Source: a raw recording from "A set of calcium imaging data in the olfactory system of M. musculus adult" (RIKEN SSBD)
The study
Two-photon GCaMP imaging in living adult mice of olfactory sensory neurons and of mitral/tufted cell dendrites in olfactory bulb glomeruli, under controlled nasal airflow. Series vary airflow rate, odor, dilution, and periodic versus continuous airflow, apparently to compare how airflow and odor affect activity at these stages.

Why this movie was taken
It is one trial of many, not chosen for its content. A tracheotomized mouse receives acetophenone 1:100 (inferred from the file label) for 12 s with artificial sniffing, one cycle per 0.6 s (inferred). Odor onset is not recorded; about 55 s is estimated from other trials of the series, so offset would be near 67 s. Cells are mitral/tufted dendrites (inferred) with GCaMP3. Both panels show the same 429 x 24 µm strip. Top: fluorescence (gray). Bottom: dF/F against the 48-53 s mean; black no change, red +30%, yellow +80%, white +150% or more (clipped), blue -25%, cyan -50%. 264 frames, 0.106 s apart, each averaging 3 scans, cover 48.0-75.8 s of an 81 s recording. dF/F is blurred (4 µm); no motion or bleaching correction.

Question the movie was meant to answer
Does fluorescence in this strip change around the odor period, and if so where, when, in which direction, and with any relation to the sniff cycle?

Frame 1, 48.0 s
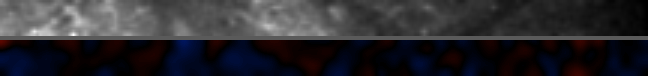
The strip most likely crosses the glomerular layer of the olfactory bulb, where mitral and tufted cells spread their apical dendrite tufts. In each glomerulus, axons of sensory neurons sharing one odorant receptor release glutamate onto these tufts, while periglomerular and short-axon cells shape the response through inhibition. Depolarization and spikes open calcium channels in the dendrites, and GCaMP3 brightens as it binds that calcium. Its decay over hundreds of milliseconds (about 0.2 s in heart cells, PMC4630588) should blunt a 0.6 s sniff rhythm to a ripple without erasing it.

Because the mouse breathes through a tracheal tube, the experimenter sets nasal airflow. The air alone can drive sensory neurons, some of which are mechanosensitive in other work, and mitral and tufted cells fire with respiration without odor (PMC5179112), so the pre-odor state need not be silent. Acetophenone will test which glomeruli are excited and which are suppressed.

At 48.0 s, about 7 s before the estimated onset, the dendrites appear to be at baseline. Two brighter, mottled stretches of neuropil, probably separate glomerular tufts, are divided by dimmer tissue, and resting brightness reflects GCaMP3 expression and focal depth as well as calcium. The dF/F deviations are weak and of both signs, and one moment cannot separate noise from a phase of a sniff-linked ripple. The dim far end is noisy point by point, but averaged over its whole width it lies within about 1% of its mean, so a real rise there would be readable.

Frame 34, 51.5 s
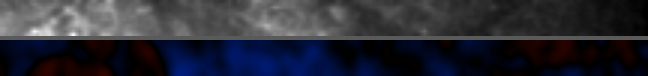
The mitral and tufted dendrites already follow the artificial sniff before any odor. From 48.0 to 51.5 s calcium in the second glomerulus rises and falls once every 0.60 s, swinging about 12% from trough to peak, with peaks near 6-8% above its mean and troughs 4-10% below. The paler neuropil beside it swings about 10% and the first glomerulus about 5-7%. At 51.5 s the second glomerulus is simply in a trough. The dim far end barely takes part, at about 2%.

Air drawn over mechanosensitive sensory neurons, or a trace of ambient odor, probably releases a small pulse of glutamate with each sniff, and GCaMP3 rides on the rhythm because it decays within a cycle. Respiratory bursts in mitral and tufted cells without odor are known from other work (PMC5179112). The first glomerulus runs about 0.1 s ahead of the second, so it is already recovering at 51.5 s while its neighbour is at its low. Different glomeruli responding at different sniff phases would do this; one shared tissue movement would have no reason to. The tissue shifts sideways by no more than about 0.2 µm with the sniff, although a small focal component cannot be excluded. Averaged over whole cycles, neither glomerulus rises or falls.

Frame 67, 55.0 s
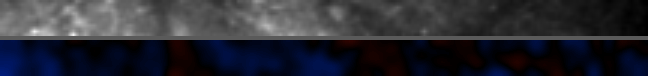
The mitral and tufted dendrites remain in their pre-odor state, with a steady airflow-linked ripple and no sustained calcium rise up to the estimated onset. The second glomerulus keeps swinging by about 12% every 0.60 s, peaking 4-9% above its mean at 51.8, 52.3, 53.0, 53.5, 54.1 and 54.8 s and falling 4-8% below it between these peaks. The first glomerulus swings less and about 0.1 s earlier, which is why the two can look opposite at one moment. The far end stays almost flat.

The cycle-by-cycle mean holds within about 1% in every region, so there is no measurable bleaching or slow calcium change before odor. A stable ripple of fixed period fits repeated sensory input better than spontaneous waxing and waning. It also gives the far glomerulus a clear background: air alone hardly drives it. The second glomerulus and its neighbouring neuropil are more airflow-driven. At 55.0 s the second glomerulus is just leaving a trough, so the next inhalation is about to begin. Missing excitation at 55.0 s says little about acetophenone sensitivity, since onset is only estimated.

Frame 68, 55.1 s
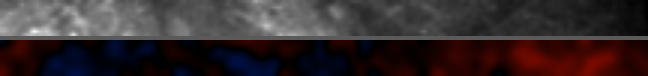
The mitral and tufted dendrites in the dim far end of the strip start to take up calcium. Between 55.0 and 55.1 s this tissue goes from its flat baseline to an average of about 9% above it, with rises of 5-14% across most of its width. That is several times its airflow-linked ripple of about 2%, so one ordinary clean-air sniff does not explain it.

The timing fits the estimated acetophenone onset, and it falls on the upswing of the sniff cycle, when fresh air reaches the sensory neurons. Incoming glutamate with dendritic spikes could lift GCaMP3 this quickly. A focal shift or a small added background would also raise dF/F most where resting fluorescence is lowest.

The two bright glomeruli are not yet excited beyond their usual rhythm. The second climbs from about 4% below its mean to its mean, as on any pre-odor sniff, and the first glomerulus's outer end rises by a similar ordinary amount. One frame cannot establish an odor response; a rise that persists or builds over following sniffs would.

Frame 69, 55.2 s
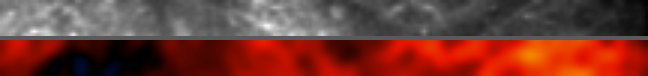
Calcium now rises abruptly across most of the mitral and tufted dendrites, which strengthens the case for odor-driven excitation. Within about 0.1 s the far end climbs from roughly 9% to 38% above its mean, and to nearly 50% in places. The paler neuropil goes from about 3% to 23%, the second glomerulus from its mean to about 20%, and the first glomerulus's outer end to about 15%. Before odor a whole sniff moved these last three regions by only 5-12%. Fine processes and a small bright spot in the neuropil brighten in place, so a sideways shift is unlikely.

The first glomerulus's middle differs, lying within a few percent of baseline at this moment. Added background light should have lifted this comparably bright tissue too, so that explanation weakens; a tilted focal shift remains possible. Sensory axons probably release glutamate together on one inhalation, with input strength or local inhibition differing between glomeruli. The far end crosses its noise level about 0.1 s before the others, a single frame. That may mean slightly earlier input, or only a stronger response in tissue with little background ripple. Acetophenone and a stronger airflow pulse remain unseparated by one sniff.

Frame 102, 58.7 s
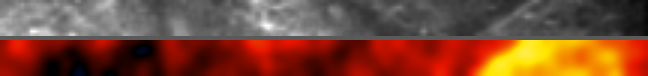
The dim far end now behaves like a separate, strongly excited glomerulus, and its mitral and tufted dendrites are recharged by every sniff. Its mean calcium reaches about 75% on the first sniff, 99% on the second and 103% on the third, at 56.6 s, then eases to about 96% by 58.4 s. Between sniffs it falls by about a quarter of the resting level. The period is 0.60 s, unbroken from the pre-odor rhythm, and 58.7 s happens to be a trough. Its oblique edge follows a thin process that brightens in place. Before odor this tissue rippled by only 2%, and movement should modulate it equally in both states, so odor-laden inhalations probably drive the swings. The build-up over three sniffs fits odor accumulating and calcium summating.

The second glomerulus peaks near 65% at 55.9 s and falls to about 46% by 58.4 s, a much faster loss than in the far glomerulus. Its troughs sink to about 20%. Receptor adaptation, presynaptic inhibition of sensory axons or periglomerular inhibition could curtail it; adapting and sustained glutamate input both occur among glomeruli in other work (PMC8059884). The first glomerulus's outer end swings around 20-25%. Its middle rises too, but only to about 14% near 56.6 s, and sinks to less than 10% by the end.

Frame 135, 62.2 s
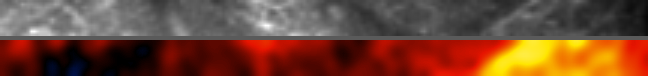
The mitral and tufted dendrites of the far glomerulus stay strongly excited but slowly lose calcium while each sniff re-excites them. Its peaks fall from about 90% above the mean at 59.0 s to 83% at 62.0 s, and its troughs from 68% to about 60%, so the decline is gradual and continues. The strong rise still ends at the same oblique process. Sensory axons probably release a little less glutamate per inhalation as receptors adapt or presynaptic inhibition builds. Bleaching is a weak alternative, because the signal was flat over the 7 s before odor.

The second glomerulus goes on swinging by about 25% every 0.60 s, with peaks near 42-45% early and 36% late and troughs near 15-20%. Its highs at 59.2 and 61.5 s and lows at 60.5 and 62.2 s are opposite phases of this sniff cycle, not a slower wavering. The first glomerulus's outer end swings between about 10 and 30%.

In the first glomerulus's middle the average rise shrinks from about 9% to 4%, and small patches slip a few percent below the mean. Such lows in mitral and tufted cells can come from reduced glutamate input, which other work favours over lateral inhibition (PMC8059884). A slow sideways drift of about half a micrometre or slight bleaching could do the same.

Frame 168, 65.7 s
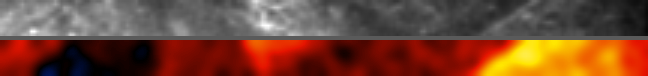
The mitral and tufted dendrites of the far glomerulus are still driven on every sniff, but their excitation keeps declining. Peaks fall from about 77% above the pre-odor mean at 62.5 s to 69% at 65.5 s, and troughs from about 58% to 49%. Since the best sniff, at 56.6 s, the peak has lost about a third, and the brightest part has gone from about 120% to 86%. The swing itself holds near 23%, so adaptation has lowered the calcium pedestal more than the pulse added by each inhalation. Receptor adaptation or presynaptic inhibition of sensory axons would explain this; adaptation is the commoner course of glomerular glutamate input in other work (PMC8059884).

The second glomerulus peaks near 30-38% and falls to about 7-14% between sniffs. Its rise is concentrated in one small group of processes, which reach about 50% at 63.9 s and probably receive stronger input than their neighbours. The low at 65.1 s and recovery by 65.5 s are one sniff cycle shared by all responding tissue.

The first glomerulus's middle has nearly lost its small average rise, and its low patches sit about 4-5% below the mean, deepening slightly at sniff troughs. Slow drift, bleaching or reduced tonic input could keep them low; inhibition remains unproven.

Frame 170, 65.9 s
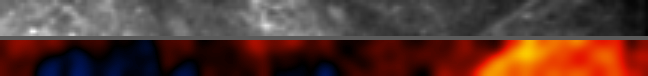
Calcium falls between sniffs in the mitral and tufted dendrites, as it has after every inhalation since odor began. Within 0.2 s the far glomerulus slips from about 65% to 46% above its mean, the second glomerulus's active processes from about 28% to 10%, and the low patches in the first glomerulus's middle spread and deepen by a few percent. The decline is stepwise and nearly simultaneous, and structures stay in place.

As glutamate release pauses, dendrites clear calcium and GCaMP3 dims, fast enough to fit part of a 0.6 s cycle.

Weakly driven tissue dims too, but regions do not lose the same share of their total fluorescence: about 13% in the second glomerulus, 11% in the far one, 7% in the first glomerulus's outer end and 4% in its middle. The far glomerulus was modulated by only 2% on clean air and is now modulated about as deeply as the second. A sniff-linked focal shift should have modulated it about equally in both states, so the swings are mainly calcium. Odor offset earlier than estimated could also begin this way; recovery on the next sniff would exclude it.

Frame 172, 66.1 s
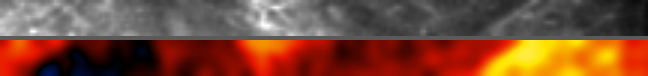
The next sniff re-excites the mitral and tufted dendrites. Calcium recovers within 0.2 s, taking the far glomerulus from about 46% back to 68% above its mean and the second glomerulus's active processes from about 10% to 35%, with their strongest part above 50%. A fall and rebound this quick is one more turn of the 0.60 s cycle, with a fresh burst of glutamate from sensory axons adding calcium before the last has cleared. It argues against odor offset having caused the dip.

The rebound is uneven. As a share of total fluorescence, the second glomerulus's processes gain about 24%, the far glomerulus and the first glomerulus's outer end about 15%, and the first glomerulus's middle about 4%. Phasic input may modulate some dendrites more, while sustained calcium or partial indicator saturation damps the far glomerulus. The first glomerulus's outer end rises slightly before the second glomerulus, as it did on clean air, so each keeps its own sniff phase. That is hard to get from one shared tissue movement.

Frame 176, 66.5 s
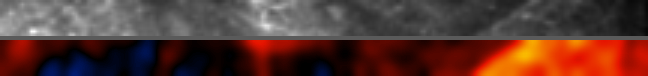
Mitral and tufted dendrites lose calcium again as sensory input lapses between sniffs. The far glomerulus holds about 70% above its mean through 66.2 s, then drops steadily to about 43% by 66.5 s. This low comes 0.6 s after the one at 65.9 s, in step with the sniff cycle that has run since before odor.

The far glomerulus retains a large calcium pedestal, so its input outpaces clearance. The second glomerulus's active processes keep about 13%, a little more in their strongest part, while the neuropil toward the first glomerulus returns to within a few percent of baseline, so its rise nearly vanishes within each cycle. The neuropil toward the far glomerulus keeps about 10%.

The loss is largest in strongly driven tissue, about 15-17% of total fluorescence in the far and second glomeruli, and smaller elsewhere, about 10% in the first glomerulus's outer end and 5% in its middle. That ordering follows the odor response, as calcium should. If odor had ended, the next rebound should be weaker or absent.

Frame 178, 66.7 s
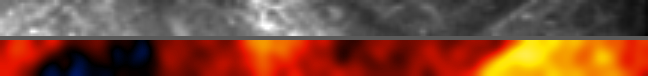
Another sniff re-excites the mitral and tufted dendrites. From 66.5 to 66.7 s calcium in the far glomerulus climbs from about 43% to 67% above its mean. The second glomerulus's active processes go from about 13% to 40%, with their strongest part above 50%, and the neuropil that had returned to baseline regains about 15%. The rebound comes 0.6 s after the last and keeps the cycle that every inhalation has followed since odor began.

The rebound is about as strong as the last, so acetophenone was still driving sensory axons on this inhalation. Airflow alone adds a ripple in the second glomerulus and its neuropil, but only about half as deep, and it hardly moved the far glomerulus before odor.

The first glomerulus's outer end recovers, while patches in its middle stay low and only shrink, so those dendrites receive weak excitation or lie in tissue lowered by drift or bleaching; inhibition is possible but unproven. Structures brighten in place.

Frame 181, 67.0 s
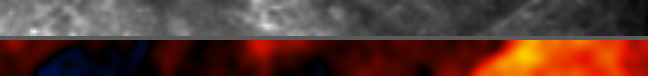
The mitral and tufted dendrites are losing calcium again after the last inhalation, as expected if sensory axons release less glutamate between sniffs. The far glomerulus barely changes until 66.8 s, then falls from about 67% above its mean to 46% by 67.0 s. The second glomerulus's active processes go from about 40% to 14%, and the nearby neuropil loses most of its rise.

The far glomerulus has not yet reached the level of its last trough, 43% at 66.5 s, and the next low is due only near 67.1 s, so 67.0 s is a point on the falling phase. Its last peak, 67%, was only slightly below the 70% of the sniff before, in keeping with its slow adaptation. Nothing yet shows that the odor drive is ending, although the estimated offset is here. In the first glomerulus's middle, the low patches shrink at 66.8 s and merge again by 67.0 s, so these dendrites share the rhythm weakly around a depressed level. A missing rebound next would point to offset.

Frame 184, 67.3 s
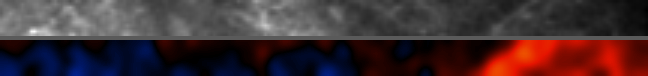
The mitral and tufted dendrites have probably lost their odor drive: calcium keeps falling through the moment when the next rebound was due, at about 67.3 s. Instead the far glomerulus declines at every step from about 46% to 24% above its mean, holding highest beside the oblique process. Losing about half its rise in 0.3 s fits calcium clearance and GCaMP3 unbinding once glutamate release stops.

The second glomerulus's active processes keep only about 2%, and tissue around them slips just below the mean. The first glomerulus, including its outer end, is now about 4-5% below it. Postodor inhibition, reduced airflow drive or slow bleaching revealed as the odor rise fades could each cause this undershoot.

The missing rebound is the first in about twenty sniffs and fits the estimated offset. If airflow continues, it also argues against movement as the source of the large swings. One skipped or delayed sniff remains possible until the decline proves lasting.

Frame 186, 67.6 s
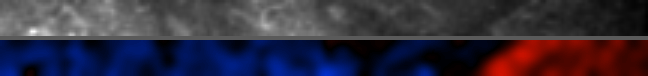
The mitral and tufted dendrites go on losing calcium, with no re-excitation since the sniff that peaked at 66.7 s. The far glomerulus falls at each step, from about 24% above its mean to 14%, an approach to baseline with a time constant of about half a second. GCaMP3 unloading takes roughly a quarter of a second in heart cells (PMC4630588), so dendritic calcium clearance probably adds to it. The remaining signal is strongest beside the oblique process, where calcium was also higher at the start; the strongly and weakly excited parts lose nearly the same fraction, so slower clearance there is not required.

The undershoot now joins both bright glomeruli and the neuropil between them, at about 7-8% below the mean. The second glomerulus's active processes have lost their rise too. Sniff troughs before odor reached this depth, but each was followed by a peak within 0.3 s, so an undershoot that lasts would be something new. Granule or periglomerular inhibition could outlast the odor, adapted sensory axons could carry less airflow drive, and bleaching could contribute. Odor offset is now more likely than a briefly delayed sniff.

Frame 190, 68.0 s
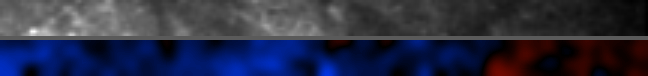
The far glomerulus's mitral and tufted dendrites have nearly cleared their odor-evoked calcium, and a second strong rebound, due near 67.9 s, does not appear. Their rise falls from about 14% above the mean to 4%, mostly by 67.8 s, then more slowly and patchily. A shrinking decline suits calcium extrusion and GCaMP3 unbinding approaching baseline without new glutamate release. A lasting end of acetophenone drive is now much likelier than one skipped sniff.

Both bright glomeruli and the neuropil between them stay about 7-14% below the mean, deepest in the second glomerulus's formerly active processes. The undershoot spans most of a cycle with hardly any ripple, whereas these dendrites swung about 10-12% on air alone before odor. Their airflow drive has therefore nearly vanished along with the odor drive. Adapted or presynaptically inhibited sensory axons, postodor inhibition of the dendrites, or an interruption of airflow could each do this. Losing a tonic airflow-driven input would lower calcium and flatten the ripple together, while bleaching alone would not flatten it. The far glomerulus's continued fall while other tissue changes less points to local calcium clearance.

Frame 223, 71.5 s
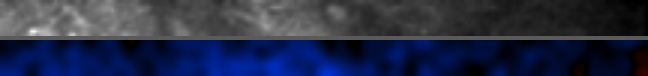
The far glomerulus's mitral and tufted dendrites finish clearing their odor-evoked calcium, reaching their mean by 68.3 s and then staying flat a few percent below it. No re-excitation follows over six sniff periods, so acetophenone drive has very probably ended.

The second glomerulus stays about 15% below its mean when averaged over whole cycles, deeper than any pre-odor cycle, and the first glomerulus's outer end about 11-12% below. The sniff ripple meanwhile returns in both. In the second glomerulus it grows from about 3% at 68 s to 6% by 71.5 s, with the same 0.60 s period and phase as before odor, so artificial airflow is still running and its weakened input is recovering. The far glomerulus again shows almost none.

The undershoot is deepest where the pre-odor airflow ripple was largest and shallow where it was small, even among equally bright tissue. That fits loss of tonic airflow-driven input, through adapted or presynaptically inhibited sensory axons, better than bleaching, which would not shrink the ripple and should not follow airflow sensitivity. Lasting inhibition of the most active dendrites would also fit. The tissue lies about 0.7 µm off its starting position, so slow drift may add to the low.

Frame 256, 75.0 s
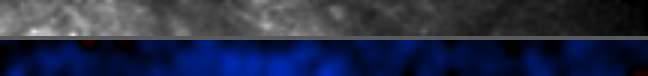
The mitral and tufted dendrites of the bright glomeruli recover toward their pre-odor state, with no second odor-like response. Averaged over whole cycles, the second glomerulus climbs from about 15% to 8% below its mean, the first glomerulus's outer end from 11% to 7% and its middle from 8% to 5%. In the second glomerulus the sniff ripple grows with it, from about 6% to 9%, approaching the 12% seen before odor. The low at 73.2 s, the rise at 74.0 s and the low at 75.0 s are phases of this ripple, not slow wavering.

Level and ripple rising together suggest that sensory axons regain their sensitivity to airflow, or that inhibition left by the odor fades. Bleaching cannot reverse, so it is not the main cause of the low. The tissue also drifts partly back toward its starting position, so a small focal contribution remains possible, but drift would not obviously rebuild a sniff-locked signal at the same phase.

The far glomerulus stays steady about 4-5% below its mean, with a ripple near 1% and no recovery. That small, fixed deficit could be bleaching or drift. Its odor-evoked calcium has been cleared without any visible lasting excitation.

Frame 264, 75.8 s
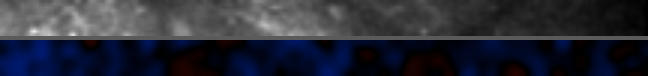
The mitral and tufted dendrites of the second glomerulus still follow the sniff cycle after odor. They start about 11% below the mean, climb to within 4-5% by 75.2-75.3 s, sink to about 12% below at 75.5 s and return to about 3% at 75.7 s. This is the latest turn of a 0.60 s ripple that has run in phase since before odor, now about 9% deep against 12% then. The paler neuropil beside them swings in much the same way, and the first glomerulus less and slightly earlier.

Airflow probably evokes small pulses of glutamate from mechanosensitive sensory axons; residual ambient odor could do the same. The fixed differences in phase and depth between glomeruli argue against tissue movement as the main cause, though a clean-air control is missing. Peaks now come close to the old mean, so most of the postodor low has recovered.

The far glomerulus stays a few percent below its mean with only weak patches and no clear matching swing. Its large excitation was therefore confined to the probable acetophenone period, the clearest odor response in this strip.

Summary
Sensory axons sharing one odorant receptor excite mitral and tufted dendrites within a glomerulus, while local interneurons limit the response. GCaMP3 reports the resulting dendritic calcium, slowly enough to blunt a 0.6 s sniff rhythm but not to hide it. From 48.0 to 55.0 s the second glomerulus rippled by about 12% every 0.60 s on air alone, the first by 5-7% about 0.1 s earlier, and the dim far glomerulus by only 2%. At 55.1-55.2 s calcium rose abruptly across most of the strip. The far glomerulus averaged 103% above its mean on the third sniff, at 56.6 s, then adapted slowly, peaking at 67% on the last sniff at 66.7 s. The second glomerulus peaked at 65% and fell to about 30-35%; the first responded mainly at its outer end. Every sniff added a pulse of calcium, about 23-25% in the far and second glomeruli. The rebound due at 67.3 s failed, and far calcium decayed with a time constant of about 0.5 s, reaching baseline by 68.3 s. The bright glomeruli then fell 8-15% below their means and nearly lost their ripple; both level and ripple partly recovered by 75.8 s.

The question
The movie answers this largely. Fluorescence rises in the estimated odor period, most in the far glomerulus (the size is a lower bound if detector offset adds to its dim baseline): absent at 48.0 s, strong at 58.7 and 66.1 s, fading at 67.6 s and gone by 75.8 s. The second glomerulus and nearby neuropil rise moderately. The first glomerulus's middle rises at most 14% and returns to baseline, with small patches about 5% low by the end of odor. All responding tissue follows a 0.60 s rhythm during odor, and the airflow-sensitive tissue also does before and after it, in constant phase. Phase differences between glomeruli, sideways shifts of at most 0.2 µm per sniff, and the far glomerulus's rhythm appearing only with odor make movement a poor explanation, though focus was not measured. After odor the bright tissue is truly below its pre-odor cycle mean; bleaching explains little of it. Onset was not recorded, and one trial without an air-only control cannot strictly assign the rise to acetophenone.

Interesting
1. Air alone drives the second glomerulus but hardly the far one, while odor drives the far one most. Mechanical and odor sensitivity may thus differ between glomeruli. The difference is secure, the mechanical origin is not, since ambient odor could contribute; test with filtered air at several flow rates and stopped airflow.

2. The postodor low is deepest where the airflow ripple was largest (correlation about -0.9 along the strip), and level and ripple recover together. Adapted or presynaptically inhibited sensory axons may pass less airflow drive for several seconds. The correlation is secure, the cause is a guess; test by imaging sensory axons or glutamate in the same trial, and with a calcium-insensitive reference for drift.

3. Glomeruli adapt at different rates: the second loses about half its peak during odor, the far one about a third, and the far pulse per sniff hardly changes while its pedestal sinks. This could reflect receptor adaptation, inhibition or indicator saturation. Confident of the difference, unsure of the cause; test with lower concentrations, a faster indicator and a recorded airflow trace.

